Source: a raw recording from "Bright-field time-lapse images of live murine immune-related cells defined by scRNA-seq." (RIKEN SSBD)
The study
The depositors filmed single live mouse cells without labels, isolated each with an automated cell picker, and profiled it by single-cell RNA sequencing, which gave its type. One set covers three cell lines (T cell, leukemia, hematopoietic progenitor); the other covers primary peripheral blood mononuclear cells (CD4+ T, CD8+ T and B cells).

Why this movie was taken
It is one of many recordings in a collection pairing images of live cells with sequencing-defined types, and was not chosen for any event. It shows one primary CD4+ T cell; any other cell in view is of unknown type. Greyscale bright field, Nikon Ti2-E inverted microscope, 20x objective, one focal plane. There is no reporter: brightness is optical contrast and depends on focus. 30 frames, 1 min apart, 0 to 29 min. The field is 32 x 32 µm, enlarged 4x from 100 x 100 pixels (0.08 µm per pixel as shown), so fine detail is interpolated. Contrast is fixed; no frames were dropped or averaged. The crop appears re-centred on the cell (inferred), so travel cannot be read from position, and surrounding objects may shift because the crop moves. No treatment, stimulus or control is recorded; medium, temperature and substrate are unknown.

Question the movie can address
What do the cell's outline, size and internal contrast look like over 29 minutes, and do they change?

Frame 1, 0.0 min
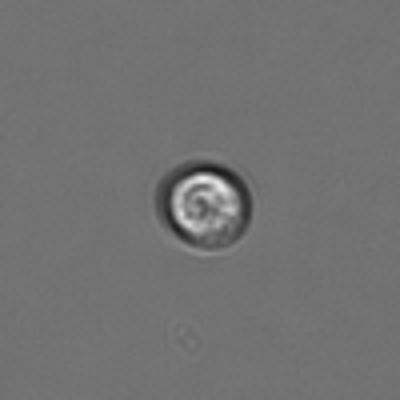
This is a single CD4+ T cell from mouse blood, a helper lymphocyte that circulates in a mostly quiescent state until its T-cell receptor meets peptide on MHC class II. In such cells a large nucleus packed with condensed chromatin fills most of the volume, and a thin cytoplasmic shell holds the few mitochondria, the centrosome and small vesicles. Beneath the membrane, a contractile actin-myosin cortex sets the shape: even tension keeps the cell round, while local actin assembly or weakening of the cortex lets it polarise, ruffle or bleb. With no stimulus recorded, the movie can test whether this cell holds its shape, size and internal organisation for half an hour or changes them spontaneously.

At the start the cell is compact and nearly round, about 7 to 8 µm across, the size expected of a small, unactivated lymphocyte, with no extended uropod. The cortex is not perfectly symmetric: a faint shoulder lies outside the dark rim on one flank, possibly a low membrane bulge or thin lamella. The mottled interior probably reflects clumped chromatin, and the duller granular patch near one edge may be cytoplasm beside an off-centre nucleus, although defocus shapes both patterns. The intact, refractile edge suggests a living cell. The faint object nearby is unidentified, perhaps a platelet or debris.

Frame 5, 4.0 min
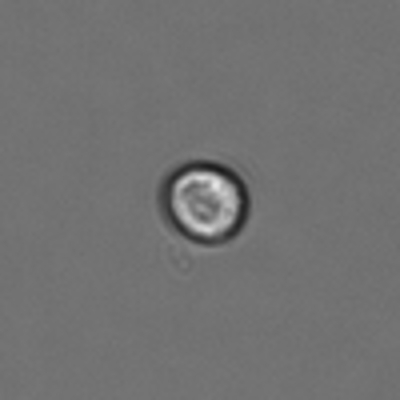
The T cell's cortex is active: one flank pushes out a small, irregular protrusion and takes it back within about two minutes. The protrusion appears at 2 min where the granular patch lay at the start, extends about 1 to 2 µm, and is gone by 3 min, leaving a rounder cell with a continuous rim. The granular patch seen at the start may therefore have been a thin, ruffling margin rather than static cytoplasm beside the nucleus. Such a short life fits a local burst of actin assembly, or a bleb that myosin contraction reabsorbed; a particle touching the cell briefly is less likely but possible.

The T cell hardly moves for two minutes, then travels about 4 µm per minute toward the unidentified object, which keeps its place against the background texture. Other cells filmed in this collection move in the same general direction, so flow or a sloping surface probably carries this one, although crawling could add to it. The mottling inside already rearranges while the cell is nearly stationary, which favours nuclear turning or focus over rolling along the dish. The slightly smaller outline probably reflects retraction or focus, not volume loss.

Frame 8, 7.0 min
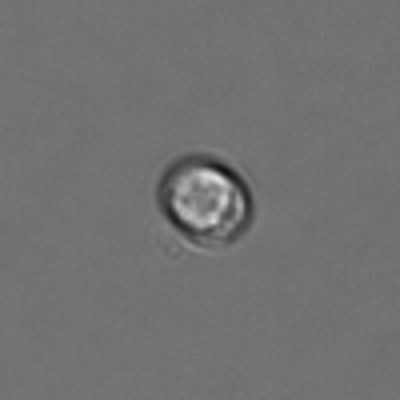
The T cell repeats its cycle of protrusion and retraction, so its cortex is remodelling recurrently even though it never takes on a lasting polarised shape. One margin softens at 5 min, and nearby, on the flank that protruded at 2 min, a narrow projection reaches about 1.5 µm beyond the rim at 6 min and is gone by 7 min. The cell then shows a granular crescent inside the rim on that same side and a broader, duller margin on the opposite side. The crescent may be a ruffle folded back over the cell, or cytoplasm and organelles beside an off-centre nucleus; rolling or tilting could expose either. Local actin assembly followed by myosin-driven retraction would suit this speed, but a bleb is still possible.

The body turns from nearly round to an oval of about 8.2 by 6.7 µm at 7 min, which probably reflects slight spreading, tilt or focus rather than swelling. The neighbouring object stays in place while the cell moves past it at about 1 to 2 µm per minute, so the changing gap between them is no sign of attraction.

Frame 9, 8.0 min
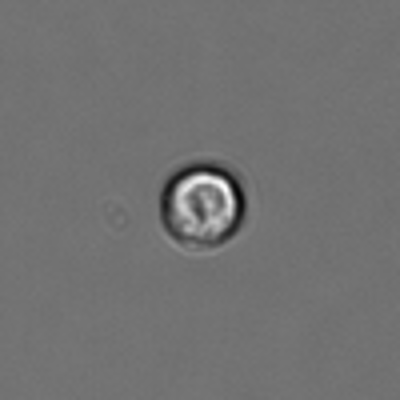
The T cell rounds up again: in one minute its oval outline of about 8.2 by 6.7 µm becomes a rounder one of about 7.4 by 6.9 µm, with a stronger rim around most of the cell. The broad dull margin is gone, and the granular crescent has left its flank. Cortical myosin probably pulled the spread margin in and restored more even tension, making the cell taller and more refractile. Rolling or a focus shift could add to this, and real volume loss need not be involved. One short stretch of cortex stays flattened where the margin was already weak at 7 min, with a thin pale fringe outside it and granular material just inside, so the rounding is incomplete.

Inside, a dark cleft now runs from the centre toward that flattened side. It may be an indentation of the nucleus, where lymphocytes often keep the centrosome, or a gap between chromatin clumps; one focal plane cannot separate these. The cell travels almost 5 µm in this minute and leaves the stationary object behind, so it was not firmly attached to it.

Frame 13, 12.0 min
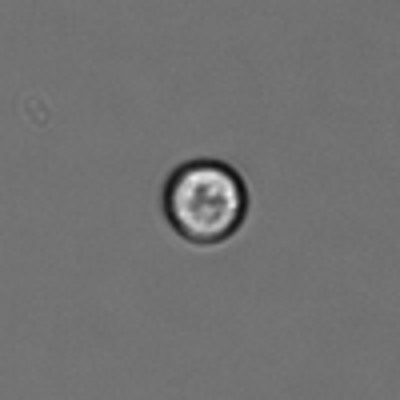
The T cell continues to round up and enters its quietest spell so far: by 12 min a continuous rim encloses the whole cell, and the outline is almost circular at about 7.2 by 7.0 µm. The flattened stretch of cortex fills out gradually, still weak and double-edged at 10 min and slightly uneven at 11 min, although the rim remains thinnest there. A faint, low-contrast fringe shows on another flank at 11 min and is gone a minute later, so the cortex is not wholly still. Cortical tension has probably evened out as myosin drew in the slack margins. There is no sign of swelling or shrinkage.

The dark cleft is still present at 9 min, then gives way to changing patches around the centre. Because the weak margin stays on the same side meanwhile, the nucleus may be turning beneath the cortex, although focus shifts could also rearrange this pattern. The pale outer fringe I linked to the weak margin remains after rounding, so it is probably at least partly optical. The cell moves steadily away from the stationary object, about 3 µm each minute, to a distance of about 15 µm, so it is at most loosely held by the surface.

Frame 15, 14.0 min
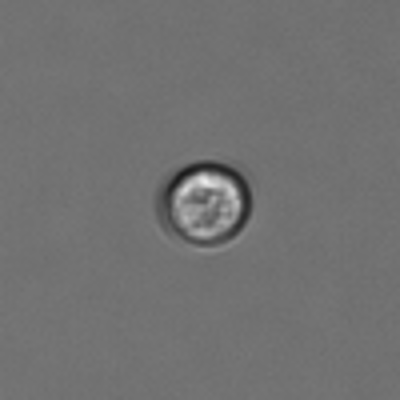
The T cell ends its quiet spell by pushing out a new margin, and this one is broad and smooth rather than narrow and irregular. It forms on the flank that carried the shoulder at the start, opposite the side of the earlier irregular protrusions. A faint fringe appears there at 13 min, and by 14 min it is a distinct crescent reaching almost 1 µm beyond the rim. Its low contrast suggests a thin or organelle-poor layer. A low lamella built by actin assembly fits this widening over successive minutes. A broad bleb, where membrane lifts off a weakened cortex, is also possible; blebs in other cells usually stop expanding within about 10 to 30 s [PMC4632591], but one-minute sampling cannot settle this.

The rounded body stays near 7 µm, so the cell extends a margin without measurable swelling. Its rim thins and dulls slightly and the interior mottling changes again, consistent with slight flattening, tilt or a focus shift. The cell left the neighbouring object well behind before this margin grew, so contact with it is unlikely to have caused the protrusion.

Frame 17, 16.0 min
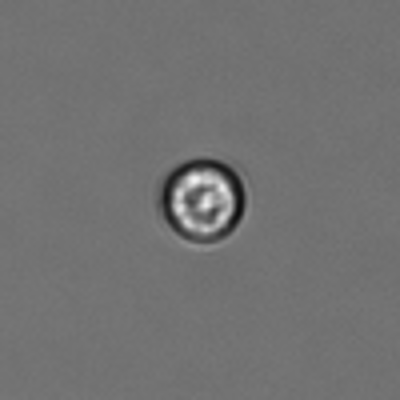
The T cell takes back its broad margin and rounds up again, so this smooth protrusion was as temporary as the earlier irregular ones. The crescent narrows to a faint fringe at 15 min. By 16 min only a small dark nub remains on that flank, and a strong, nearly even rim encloses the cell. The whole episode lasts about three minutes, with growth and withdrawal each spread over more than one frame. Actin disassembly and myosin contraction would withdraw a lamella at this pace, but blebs in other cells also retract over a minute or two, so the mechanism stays open.

At 15 min the rim briefly thins on the lower part of the opposite flank, then recovers. That may be a second slack stretch of cortex, or tilt as the cell rounded. The body remains just under 7 µm, without clear volume change. Inside, a bright core ringed by darker patches replaces the diffuse mottling. This probably reflects a taller, more lens-like cell, nuclear turning or focus, rather than chromatin reorganisation.

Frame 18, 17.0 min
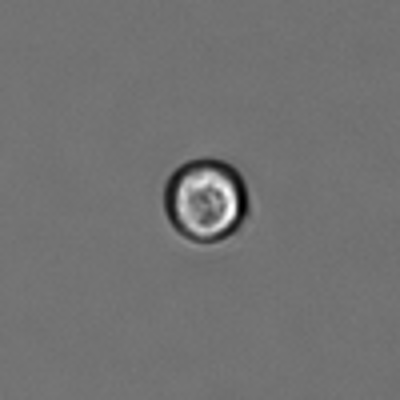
The T cell completes the withdrawal of its broad margin, and the small nub left on that flank is gone. Its cortex now becomes slightly asymmetric on the opposite side: the rim there is thicker and darker, ending in a slight corner with a faint tip less than 0.5 µm long. This lies near the stretch that thinned at 15 min, so a second site of cortical remodelling is possible, perhaps a small ruffle or a bleb beginning. One frame cannot separate that from a slight tilt, and the cell is otherwise round and still just under 7 µm across.

Inside, the bright core gives way to a darker, mottled centre within a smoother bright ring. Such a complete change in one minute, with the outline nearly constant, supports focus, tilt or nuclear turning over chromatin reorganisation. The dark centre may be the nucleus, but its edge could equally be a lens effect of the rounded cell.

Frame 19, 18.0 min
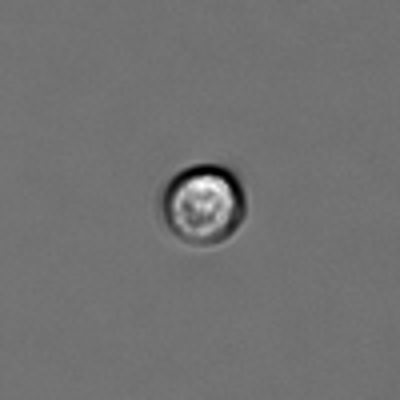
The T cell's second site of cortical remodelling persists but changes form, which makes a passing tilt a less complete explanation. The faint tip seen at 17 min is gone. In its place, that flank carries a short, duller stretch of rim, with a blunt corner and a grey layer between the inner and outer edges. The cell has probably drawn in the tip while a small, low ruffle or shallow bleb occupies the same stretch of cortex. It remains far smaller than the crescent of 14 min.

The rim is now darkest along the upper side and paler along the lower side, so the cell has probably also tilted, or become taller on one side. The body is about 7.1 by 6.5 µm, a difference from 17 min too small to show volume loss. The bright core returns among dark patches, so this internal pattern recurs within minutes, again favouring focus or nuclear turning over chromatin reorganisation.

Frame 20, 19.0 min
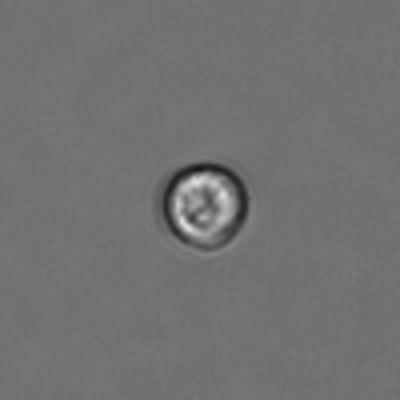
The T cell's slack stretch of cortex now bulges outward. The blunt corner seen on the flank at 18 min has smoothed out, and the neighbouring lower margin pushes out into a shallow, blunt point; the cell is about 7.4 by 7.0 µm. A pale grey wedge lies between the mottled interior and the thinned rim here, much like the low-contrast crescent of 14 min, so it is probably a layer of organelle-poor cytoplasm. Local actin assembly or a shallow bleb could produce it. A faint smooth fringe also returns on the flank that carried the 14 min crescent, so the cell may be extending margins at two sites, or its tilt may be exposing low edges on both.

Elsewhere the rim is thinner and more even, so the tilt I inferred at 18 min has probably eased; with slight flattening or a focus shift, this could account for the larger outline without volume gain. A dark, branching cleft replaces the bright core, another rapid switch that fits nuclear turning or focus. A tiny speck on the flank may be a short membrane projection or debris.

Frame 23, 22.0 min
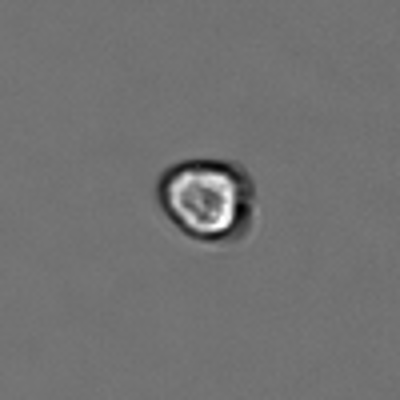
The T cell now reshapes its whole body, whereas most earlier protrusions left the body nearly round. The palest stretch of cortex lies farther along the lower margin at 20 min. By 21 min that stretch has tightened into a stronger rim, while a faint fringe appears on the flank that carried the corner at 17 to 18 min. Within the next minute that flank flattens and carries two low-contrast lobes reaching about 1 to 1.4 µm beyond it, with a notch and a very dark spot between them. The body becomes angular, about 8.3 by 6.6 µm including the lobes.

Cortical contraction probably squeezed the body as the membrane advanced here. The lobes could be thin actin-driven lamellae or adjacent blebs, and the dark spot a folded ruffle, a thick cytoplasmic knob or a bound particle. The cell also moves about 5 µm against the background in that minute, so release from a brief attachment or drag could have helped deform it. This could be the start of polarisation, but one frame cannot show that it lasts.

The dark, mottled centre elongates within a brighter ring, perhaps the nucleus deforming or turning with the body, although focus also affects this contrast.

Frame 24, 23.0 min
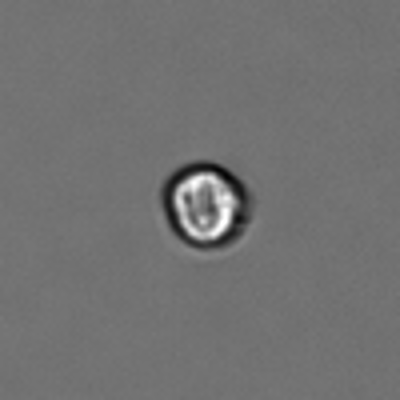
The T cell abandons most of the advance within a minute, which weakens my suggestion that polarisation was starting. The two lobes shrink to a faint fringe and a dull stretch of rim, while the angular body becomes rounder, about 7.7 by 7.0 µm from roughly 8.3 by 6.6 µm. Cortical myosin probably drew the lobes in and restored more even tension, although the body could also have flowed partly into them. The projected area falls by only a few percent, as expected when the lobes withdraw, so this is redistribution rather than volume loss.

The dark spot persists on the same flank, smaller and beside a slight notch, so that stretch of cortex has not fully recovered. Its survival fits a folded ruffle or thick knob outlasting the thin lobes, but a bound particle remains possible.

The mottled centre now lies lengthwise along a different axis, and a bright patch bulges toward the former lobes. The nucleus may have turned or cytoplasm shifted there; cell rolling or focus could produce the same pattern.

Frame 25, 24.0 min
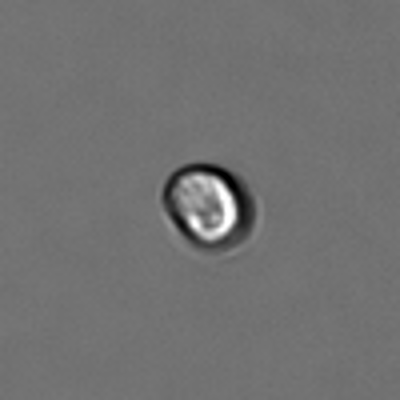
The T cell pushes out a margin again on the flank that withdrew its lobes a minute ago, but this time as one smooth, broad crescent. It extends roughly 1 µm beyond the dark rim, and the cell becomes egg-shaped, about 8 by 6.6 µm, with a straightened side next to the crescent. Renewed activity here suggests that this stretch of cortex stays predisposed to protrude, so my 23 min reading that the advance had been largely abandoned now looks premature. A low actin-driven lamella or a broad bleb could both look like this; lasting polarisation remains unproven.

The dark spot and notch have disappeared into the smooth margin. That favours a fold or thick knob of membrane that has opened out, although a particle could have detached or moved out of focus.

The mottled centre is slanted along the new long axis, and the bright inner ring is lost at the end opposite the crescent. The nucleus may be elongating or shifting with the body, but tilt could produce this too. The longer outline need not mean swelling.

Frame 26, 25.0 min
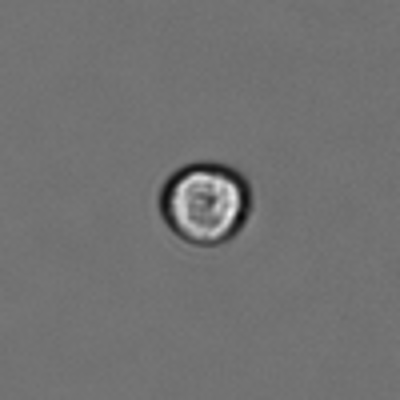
The T cell withdraws its smooth crescent within a minute and becomes rounder, so this second advance from the same flank does not become lasting polarity either. The egg-shaped outline of about 8 by 6.6 µm shortens to about 7.7 by 6.9 µm, still slightly oval, and the straightened side curves out again. Myosin contraction probably drew the margin in as cortical tension evened out. The cell barely moves against the background in this minute, so transport is unlikely to have caused the change. The withdrawal is faster than that of the 14 min crescent, which would suit a bleb, but a collapsing lamella remains possible. The cell redistributes its contents without clear volume change.

That flank is still slightly flattened and carries a small, very dark spot in its rim, near where the earlier spot disappeared. A membrane fold that reforms as the margin retracts would explain this, although a bound particle returning to focus could too.

The mottled centre loses its slant, and a bright ring encloses it again. The nucleus has probably rounded or turned with the body, with tilt or focus contributing.

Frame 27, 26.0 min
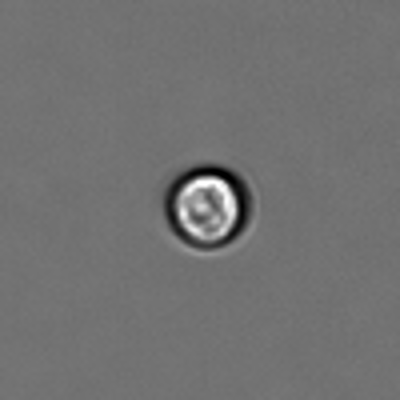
The T cell finishes rounding up after its second failed advance, and its cortex is again under more even tension. The slight flattening on the recently active flank has filled out, and the outline goes from about 7.7 by 6.9 µm to nearly circular at about 7.3 by 7.0 µm. Myosin probably drew in the last slack margin, making the cell taller. A stronger rim and brighter inner ring fit that more lens-like shape, though a focus shift would enhance both, so the smaller outline is not evidence of volume loss. The rim remains thinnest along the lower margin, as it has for most of the movie.

The very dark spot has merged into a smooth rim. Its disappearance as the flank rounds fits a membrane fold being smoothed out better than a firmly bound particle, although it could have left the focal plane.

Inside, a bright core beside a slanting dark band replaces the mottled centre. A similar core appeared when the cell rounded at 16 min but also at 18 min when its rim was uneven, so cell height alone may not explain it; nuclear orientation or focus probably contributes.

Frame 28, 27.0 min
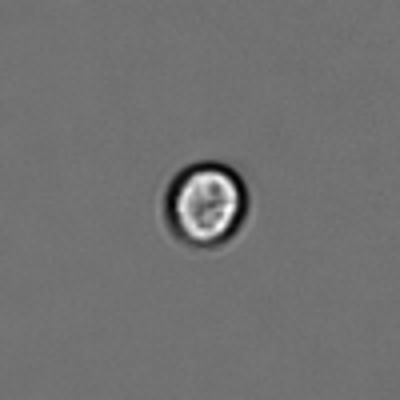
The T cell largely holds the rounded shape it regained at 26 min. The outline, about 7.4 by 6.9 µm, differs too little from a minute earlier to show stretching. The lower margin still has the thinnest rim, and the pale stretch shifts slightly to one side, but it is no weaker overall than at 26 min. This stretch has been the palest for most of the movie, so a standing asymmetry of the cell or of the optics explains it better than a fresh loss of cortical tension. No lobe or crescent has formed, so cortical tension has probably changed little.

Inside, the bright core gives way to a branching dark cleft that reaches one flank, with a separate round dark spot nearby. The cleft resembles the one at 19 min, so the nucleus has probably turned, or a different level is in focus. The spot could be a chromatin clump, the nucleolus or a vesicle; bright field cannot distinguish these.

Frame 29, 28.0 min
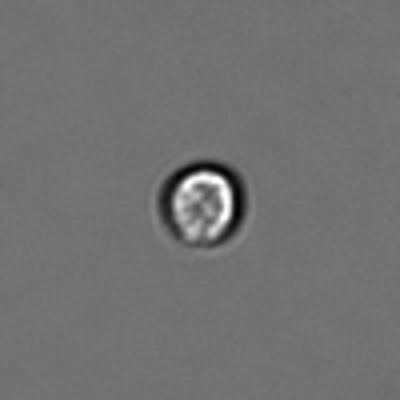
The T cell's lower cortex may be loosening now, since the rim there turns thinner and greyer within a minute while the rest stays strong. The margin is slightly flattened, and a small corner marks where it meets the stronger rim on one flank. Actin and myosin could be less contractile along this stretch, but the rim was as pale here at 25 min, when no protrusion followed, and the cell has not yet protruded beyond its outline. Slight tilt or the lasting optical asymmetry of this side could produce the same look. The outline widens from about 7.4 by 6.9 µm to roughly 7.5 by 7.1 µm, which slight flattening or tilt could explain without swelling.

Inside, the bright ring opens at the slack margin, and a grey channel runs from the mottled centre to it. At 8 min a cleft also pointed toward a flattened stretch, so the channel may be a nuclear indentation or cytoplasm reaching the weak cortex. Tilt could produce both the open ring and the dull rim, since the opposite side stays dark and strongly refractile. The round spot is gone, favouring a feature that turned or left focus.

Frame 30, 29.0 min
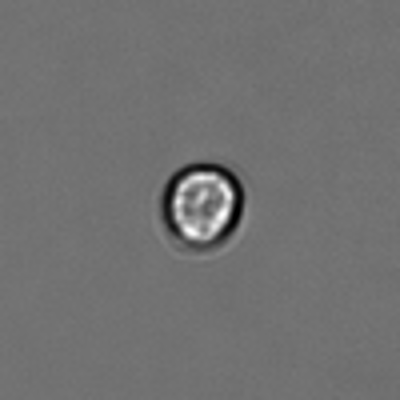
The T cell's lower cortex now seems to give way to a low protrusion, near the margin that flattened at 28 min. A faint grey crescent, about 0.5 to 0.8 µm deep, lies outside the rim there, and the pale outer fringe shifts outward with it. This layer resembles the start of the 14 min crescent, so a thin lamella or shallow bleb is likely, though tilt or defocus could contribute. The dark-rimmed body narrows from about 7.5 by 7.1 µm to 7.3 by 6.8 µm and tapers toward the crescent, so contraction elsewhere may be pushing cytoplasm into it, without clear volume change.

The bright inner ring closes again and the grey channel shrinks to a small patch, which weakens my idea that it was a lasting nuclear indentation.

Over 29 minutes, the cell stays roughly 7 µm across and alternates rounding with brief protrusions, none becoming stable polarity, while it is displaced about 60 µm against the background. The movie ends before this protrusion's fate is visible.

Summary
A small, circulating CD4+ T cell keeps its shape through an actin-myosin cortex under the membrane. Even tension rounds the cell; local actin assembly or cortical weakening lets a margin advance, and contraction probably draws it back. This cell alternated between these states without a recorded stimulus. Small irregular protrusions came and went at 2 and 6 min, and the body was oval at 7 min; rounding and a quieter spell followed to 12 min. A broad, smooth margin grew on the opposite flank at 13 to 14 min and was withdrawn by 16 to 17 min. The lower cortex bulged slightly at 19 min. The strongest reshaping came at 22 min, with two lobes and an angular body, and at 24 min, with an egg-shaped body and a crescent; the cell was nearly round again by 26 min. The lower margin flattened at 28 min, and a low crescent appeared there at 29 min. No protrusion became lasting polarity. Meanwhile the cell was displaced about 60 µm past a stationary neighbour and the background texture, probably mostly passively. Actin, myosin and membrane were not labelled, so these mechanisms are inferred.

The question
Largely answered for outline, partly for contrast. The outline changes repeatedly but reversibly: nearly circular at 12 and 26 min, oval at 7 min, bulged at 19 min, angular at 22 min, egg-shaped at 24 min, and tapered with a crescent at 29 min. The projected body stays around 7 µm across, reaching about 8.2 µm along its long axis at 7 and 22 min, with no sustained growth or shrinkage. Volume cannot be measured, because height, tilt and focus are unknown. Internal contrast changes nearly every minute, about as much when the cell is almost stationary as when it travels, so rolling along the dish is not enough to explain it; nuclear turning, tilt and focus remain. The rim and inner ring are also stronger from 21 min onward than in the first 16 min. Other cells in the collection show slow drifts in contrast too, in either direction, so focus drift is the simplest explanation. The rim is palest along the lower margin almost throughout, so a pale rim there is weak evidence for local loosening.

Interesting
1. The cell moves about 2.6 µm per minute on average, in steps of up to 5 µm with near-pauses at 0 to 2, 4 to 5, 17 to 18, 20 to 21, 24 to 25 and 27 to 28 min. Confidence in the displacement is high, because the neighbouring object stays fixed to the background texture. Five other cells of the collection move in the same general direction, so flow or a sloping surface probably carries them; the pauses could be brief adhesion. Confidence in that cause is low. Tracer beads, or an integrin-blocking antibody, would separate transport from crawling and attachment.

2. Protrusions return to similar places: irregular ones on one side at 2, 6, 17 to 18 and 22 to 24 min, and smooth, low-contrast margins on the opposite flank at the start, 14 and 19 min. The two sides may differ in cortical strength or signalling. Confidence is low to moderate, because the cell may turn or tilt. Fast 3D imaging of actin, myosin and membrane would test this and distinguish lamellae from blebs. Arp2/3 inhibition would be informative, since T cells with reduced Arp3 lose lamellipodia and bleb instead [PMC7028084].

3. A very dark spot accompanies the lobes at 22 to 23 min, vanishes into the crescent at 24 min and reappears near there at 25 min. It may be folded membrane that opens and refolds, storing surface area. Confidence is low; a bound particle remains possible. Membrane dye or correlative electron microscopy could decide.

